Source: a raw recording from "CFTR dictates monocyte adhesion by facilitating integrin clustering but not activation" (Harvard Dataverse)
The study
The authors ask how the chloride channel CFTR, mutated in cystic fibrosis, affects monocyte adhesion and the integrins involved. In these assays monocytes are filmed in a flow chamber with or without the chemokine CCL2 and with 0, 10 or 50 uM CFTR inhibitor, on three experiment days.

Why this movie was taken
It is one field of many in the collection, from 2022-09-14, with no CFTR inhibitor and no CCL2 (the latter inferred from the folder label). 'Adherence' names the assay, not what each cell does. The cell source is not recorded for this assay; other folders use human blood monocytes. The paper describes a coating of P-selectin and ICAM-1. Single-panel greyscale transmitted light with DIC-like relief; no fluorescence, so integrins cannot be seen. Dark bands at top or bottom appear to be channel walls. 512 x 512 px, about 0.97 um per pixel (inferred); 30 raw frames, 0.1 s apart (inferred), 0 to 2.9 s, with fixed contrast and no registration or shading correction. Shear stress and time since flow began are unknown; no addition during the movie is recorded. Cell density differs between fields.

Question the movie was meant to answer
How do monocytes behave on the coated surface under flow without chemokine or inhibitor, and does this differ between cells?

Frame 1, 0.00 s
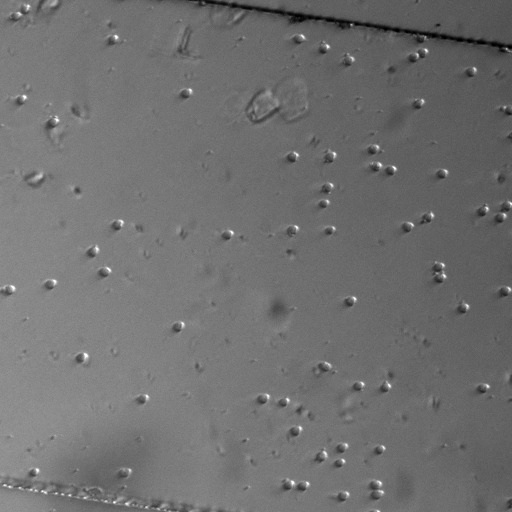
Monocytes are being tested here for how they catch hold of a vessel-like wall under flow. The chamber floor, reportedly coated with P-selectin and ICAM-1, stands in for inflamed endothelium. In such systems, PSGL-1 on the cell's microvilli forms fast, short-lived bonds with P-selectin, so the cell tethers and rolls. Firm arrest needs the β2 integrins LFA-1 and Mac-1, which bind ICAM-1 strongly only once they extend and open, typically after a chemokine such as CCL2 signals through its receptor. With no CCL2 and CFTR uninhibited, this field gives baseline behaviour: whether selectin bonds alone keep cells rolling, or some integrins are already active enough to hold them.

About sixty cells lie scattered between the channel walls, mostly single, with some in pairs or small groups. Nearly all are compact and round, roughly 10–12 µm across, as expected for monocytes, so they have not begun the spreading that can follow stable integrin adhesion. A few are less regular: one near the upper wall and one of a pair in the upper downstream corner have slightly drawn-out edges, perhaps from firmer attachment. Several carry small knobs at their edge, which could be membrane blebs, ruffles or attached platelets or debris. Their sharp focus places them at or near the coated surface, but one frame cannot separate rolling from arrest or slow drift; displacement over the next frames will.

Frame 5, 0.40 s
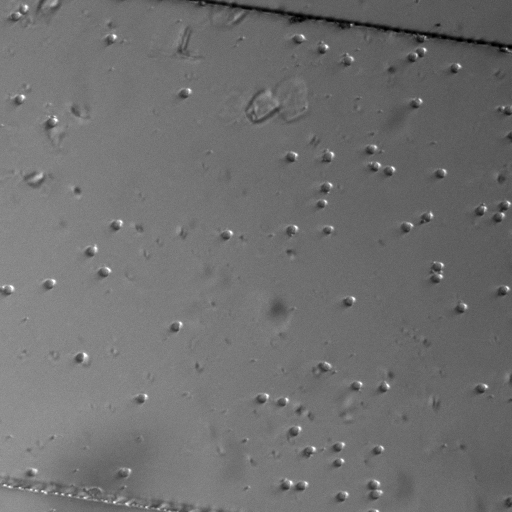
Most monocytes are rolling, not arrested: they have crept about 1–2 µm in 0.4 s, roughly 3–4 µm/s, all in the same direction along the channel, while debris on the floor stays put, so this is not stage drift. Such slow travel fits PSGL-1–P-selectin bonds breaking at a cell's rear as new ones form at its front, though the bonds themselves are unseen and partly active integrins might add drag.

Cells differ. One near the upper wall lurched about 16 µm, nearly all of it in the first 0.2 s, then crept. One near the lower wall lurched about 12–13 µm, fastest between 0.1 and 0.2 s, and braked more gradually. They probably lost their load-bearing tethers, were carried by flow and were caught again. The lower cell's edge knobs shifted as it went, suggesting it turned. In one close pair, a cell moves ahead of its partner, so their tethers fail independently. A few cells do not move measurably, including one near the upper wall and one of the corner pair; this could be integrin arrest, other firm sticking or just a pause between steps.

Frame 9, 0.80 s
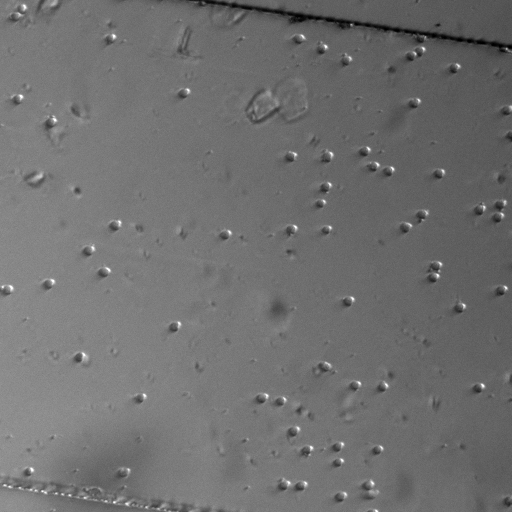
Most monocytes keep rolling at about 3 µm/s, so bonds are still being broken and replaced at roughly matching rates. Superimposed on that are uneven, cell-by-cell steps. One cell in a loose trio covers about 6 µm over the whole interval, sidestepping slightly as it goes. Another moves about 5 µm, fastest between 0.5 and 0.6 s, and then slows again. A sudden advance followed by braking fits the loss of a few load-bearing selectin bonds, with the remaining or new ones taking up the force; in mouse neutrophils on P-selectin, breaking a single membrane tether makes the cell jump forward (PMC4928115). The second cell's edge knob lags behind its body, as expected if the cell turns over the surface rather than slides.

In a touching pair near the lower wall, both cells step forward, and one is smeared at 0.8 s, probably because it has just slipped. Faint streaks along the flow are probably unbound cells blurred by speed. The clearest one crosses mid-channel from 0.6 s at about 1.8 mm/s, some 600 times faster than a typical roller, which shows how strongly adhesion slows the bound cells. A few cells remain almost still, making stronger holding more plausible, but 0.8 s cannot establish integrin arrest.

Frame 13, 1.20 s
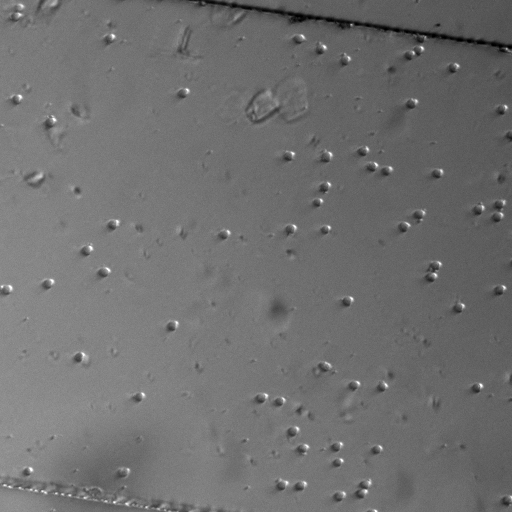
Rolling continues at about the same pace: a typical monocyte advances another 1–2 µm downstream, so tethers still break and re-form without any general shift toward arrest. The clearest event is in the touching pair near the lower wall. The cell that had faded moves about 5–7 µm further by 0.9 s, passes its partner, then creeps and regains its sharp outline. The fading therefore probably marked motion blur as tethers failed, and the recovery marks recapture at the surface rather than lasting detachment. Its partner moves only about 3 µm.

In the corner pair at the upper downstream end, the two cells part ways. One is fixed to the floor and does not move at all. The other has been creeping past it and starts to fade at 1.2 s, so its hold is probably failing. A fast unbound cell skims past the pair at 1.1 s and may have knocked it, although contact cannot be resolved.

Smaller steps occur elsewhere: a cell at the upstream edge gains about 4 µm, with its biggest advance between 1.0 and 1.1 s. In a pair at mid-channel, one cell moves about 2 µm while its neighbour barely shifts, so local flow alone is unlikely to explain the difference; bond number or strength probably does. A few scattered cells stay within about half a micron. Partly active integrins could hold them, but dense selectin bonds could too.

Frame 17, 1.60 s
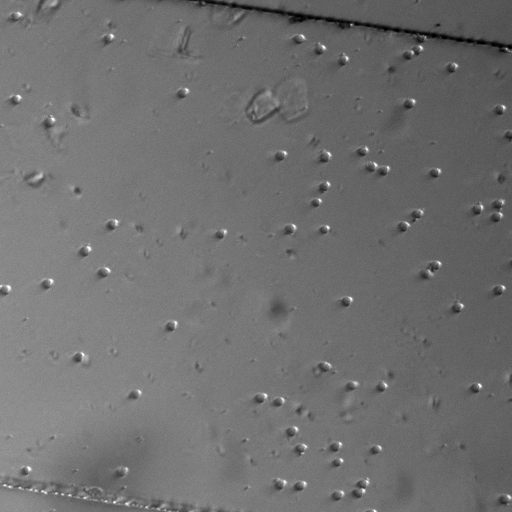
Rolling remains the common state: a typical monocyte advances about 1–2 µm, consistent with selectin bonds breaking and being replaced at a balanced rate. One cell about a third of the way down from the upper wall instead goes through a brief slip and recapture. It smears along the flow, covers about 6 µm within 0.2 s, then nearly stops as a sharp, round cell. This probably reflects failure of its load-bearing tethers, with new bonds, or tethers drawn out from its surface, taking the load; the blur comes from its speed.

In the close mid-channel pair, one monocyte holds still while its partner moves about 6 µm, mostly in the last 0.1 s, and veers partly across the flow. It may be deflected around its neighbour or pivoting on an off-centre tether. In the upper downstream corner, the fading cell is gone by 1.3 s. It probably detached into the flow, because its neighbour's outline is unchanged, which rules against overlap; the field edge is close enough that a fast exit would leave no trace. That neighbour does not move at all, so two touching cells under nearly the same flow are held very differently. A few scattered cells barely move and stay round.

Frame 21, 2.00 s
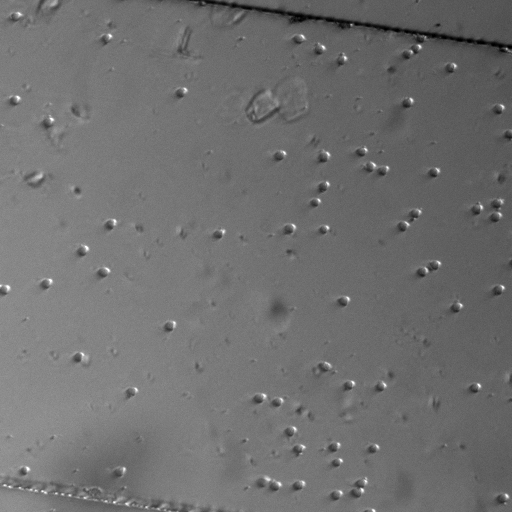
Most monocytes still roll at about 3 µm/s, so bond breakage and replacement remain near balance. Two recent slips end in recapture. A cell near the lower-wall cluster regains a sharp outline after about 3 µm. The moving partner of the close mid-channel pair sharpens too and creeps 3–4 µm, while its neighbour advances under 1 µm. It drifts slightly across the flow, settling more directly downstream of the neighbour. This supports pivoting on an off-centre tether, perhaps on the neighbour itself, though a glancing deflection is possible.

Near the lower wall, a free-flowing cell is caught. It approaches as a fast streak at 1.7 s, at well over 1 mm/s, and by 1.8 s has been braked to a blurred body among two spaced, slowly rolling monocytes. By 2.0 s it has shifted past the leading one and lies just downstream of it, as that cell steps about 4 µm. Because it stops beside cells already on the surface, cell-to-cell contact probably helped to catch it, as when adherent leukocytes capture flowing ones in other systems. A direct bond to the coating or a simple collision could also have slowed it. Several scattered cells still barely move, round and unspread.

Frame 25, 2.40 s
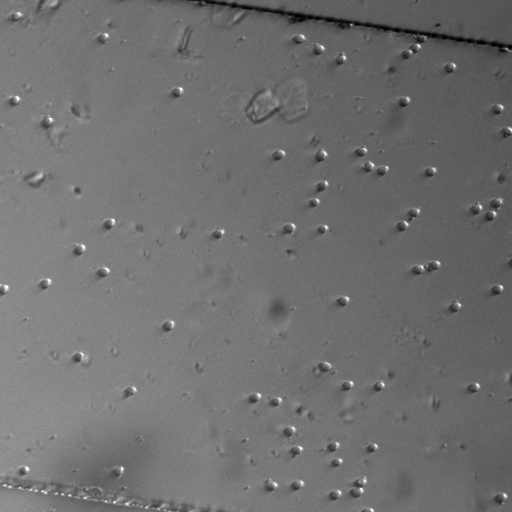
Most monocytes keep rolling, typically advancing 1–2 µm, while several take steps of roughly 4 µm, so bond turnover stays uneven between cells. The clearest loss is near the lower wall: the blurred newcomer remains next to its neighbour until about 2.1 s, then is gone by 2.2 s, when a faint streak runs downstream from where it had been. It therefore re-entered the flow after about 0.4 s of contact, probably too weak to hold it. The neighbour steps downstream at about the same time, perhaps because the departing cell pulled on it, but stays at the surface.

In the upstream-side trio, one monocyte slips about 5 µm, mostly between 2.1 and 2.3 s, blurs briefly and then slows, consistent with tether failure and recapture. In the close mid-channel pair, the downstream cell moves about 4 µm farther and swings further into line with its nearly still partner. The distance between their centres widens from about 14 to 17 µm, exposing a small body in the gap. If this is a linking platelet or membrane fragment, the link must be stretching; it could also be only debris carried by one cell. Most of the slowest cells remain round.

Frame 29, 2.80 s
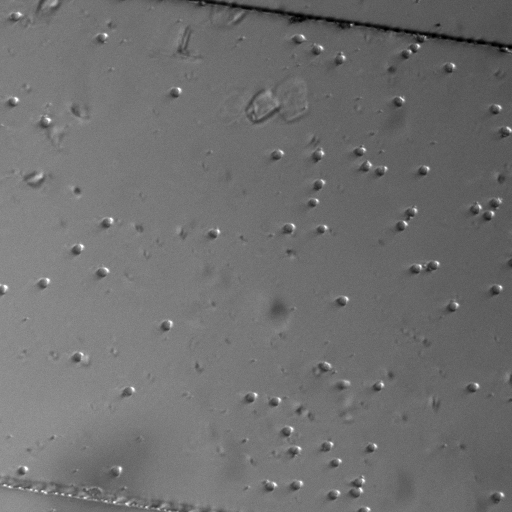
The monocyte population is still mostly rolling, with typical advances of 1–2 µm, so there is no shift toward arrest or mass release by 2.8 s. One cell, lying upstream of the loose trio, slips almost 6 µm, smearing at 2.5 s and turning sharp and nearly still from 2.6 s. In the lower-wall cluster another cell slips about 5 µm between 2.4 and 2.6 s and also slows. Recapture within about 0.2 s, after sliding less than a cell diameter, could mean that P-selectin is dense enough for quick re-binding, or that surviving tethers took the load. Below mid-channel, another monocyte has just blurred and jumped a few micrometres by 2.8 s; its tethers have probably failed, but whether it is recaptured is not yet visible.

In the swinging pair, the downstream cell creeps about 2 µm while its partner moves about 1 µm. The small body between them shifts about 2 µm downstream too, keeping pace with the downstream cell. It is therefore not debris fixed to the floor, and is probably attached to that cell; whether it also links the partner is unclear. Several isolated cells have scarcely moved, most of them round, so strong selectin bonding and partial integrin activity both still fit.

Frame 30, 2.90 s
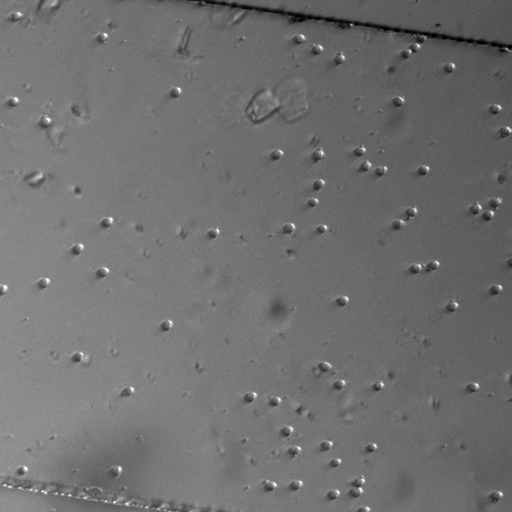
The monocyte that had just lost its hold below mid-channel appears to be caught again: it travels 3–4 µm farther downstream and turns from a smear into a sharp, round cell at the surface. As its slip began only just before 2.8 s, it slowed within about 0.2 s, like earlier slips, probably because fresh PSGL-1–P-selectin bonds or surviving tethers took the load; a single sharp frame cannot show that it stays held.

As that slip ends, another begins. In a close pair right of mid-channel, one cell jumps about 3 µm and smears along the flow while its neighbour barely moves, so its tethers have probably failed independently; the movie ends before its fate is visible.

Most other cells move half a micron or less, in keeping with continued slow rolling. Without added chemokine or inhibitor, rolling broken by brief slips is the common state over these 2.9 s, with clear differences between cells. At the slow end are a few cells, mostly round, that crept only 2–4 µm, and one near the upper wall and one in the upper downstream corner that never moved. Whether integrins hold any of them is unresolved.

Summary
Monocytes in flow are slowed by adhesion to a surface reportedly coated with P-selectin and ICAM-1. In such systems, PSGL-1–P-selectin bonds form and break quickly, so cells roll; activated β2 integrins binding ICAM-1 can stop them. No bonds are visible here, so motion is the evidence.

From 0 to 2.9 s, most of about sixty cells, nearly all round, crept downstream at around 3 µm/s, while floor debris stayed still. Unbound cells crossed as streaks at roughly 1.8 mm/s or faster, so adhesion slows a roller some 600-fold. Brief slips broke the rolling. Two cells lurched about 16 and 12–13 µm by 0.4 s; others slipped several micrometres at various later times and usually slowed within about 0.2 s, probably as new or remaining tethers took the load. Losses were few. A cell in the upper downstream corner faded at 1.2 s and was gone by 1.3 s, while its touching neighbour never moved. A free cell was caught among two rollers near the lower wall at 1.8 s and left as a streak by 2.2 s. No cell was seen to spread during the movie, and the population did not shift toward arrest or release.

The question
The movie answers this partly. Without inhibitor or, as inferred, CCL2, slow rolling with intermittent slips is the common behaviour, and cells clearly differ. Over 2.9 s the typical cell travels about 10 µm, just over half travel 5–12 µm, three exceed 20 µm, a few creep only 2–4 µm, and one or two per side of the field do not move at all. Neighbours differ too: at mid-channel one cell swings past a slower partner, and in the corner pair one cell stays fixed while the other is lost, so flow alone is unlikely to explain the contrast.

Other fields of the same day give context. In two more untreated fields most cells also roll, with only about 7–8% moving less than 2 µm, while in one field with CCL2 about 97% of tracked cells stay that still. That agrees with chemokine-triggered arrest, but one field, with many more cells, is not a test of it. The still cells here could be held by integrins: in neutrophils, P-selectin binding can activate β2 integrins near the bonds within a second without chemokine (PMC9692129). Dense selectin bonds or nonspecific sticking also fit; motion without integrin labels cannot decide, and this field cannot show what CFTR inhibition changes.

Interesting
1. One monocyte swings around its slower partner, gradually from about 0.4 s and fastest at 1.5–1.6 s, until it lies downstream. Their centres move from about 11 to 18 µm apart, so any link stretches and is not a rigid pivot. A small body in the gap travels with the downstream cell. Confidence is high for the swing, low for a link. Test: label platelets (CD41) and membrane, and block PSGL-1 or P-selectin.

2. A free-flowing cell was stopped beside two slow rollers, slid past the leading one and was released about 0.4 s later. Cells already on the surface may help to catch others, but only briefly here. Confidence is high for the stop and release, low for the mechanism. Test: compare capture rates beside adherent cells and on bare coating, with L-selectin or PSGL-1 blocked.

3. Several slipping cells are recaptured within about 0.2 s, often within one cell diameter. Neutrophils on P-selectin jump when a tether breaks and carry other tethers averaging about 10 µm at high shear (PMC4928115), so stretched tethers could provide this reserve; so could dense P-selectin. Confidence is high for the slowing, low for the mechanism. Test: faster imaging with membrane dye while varying P-selectin density and shear.

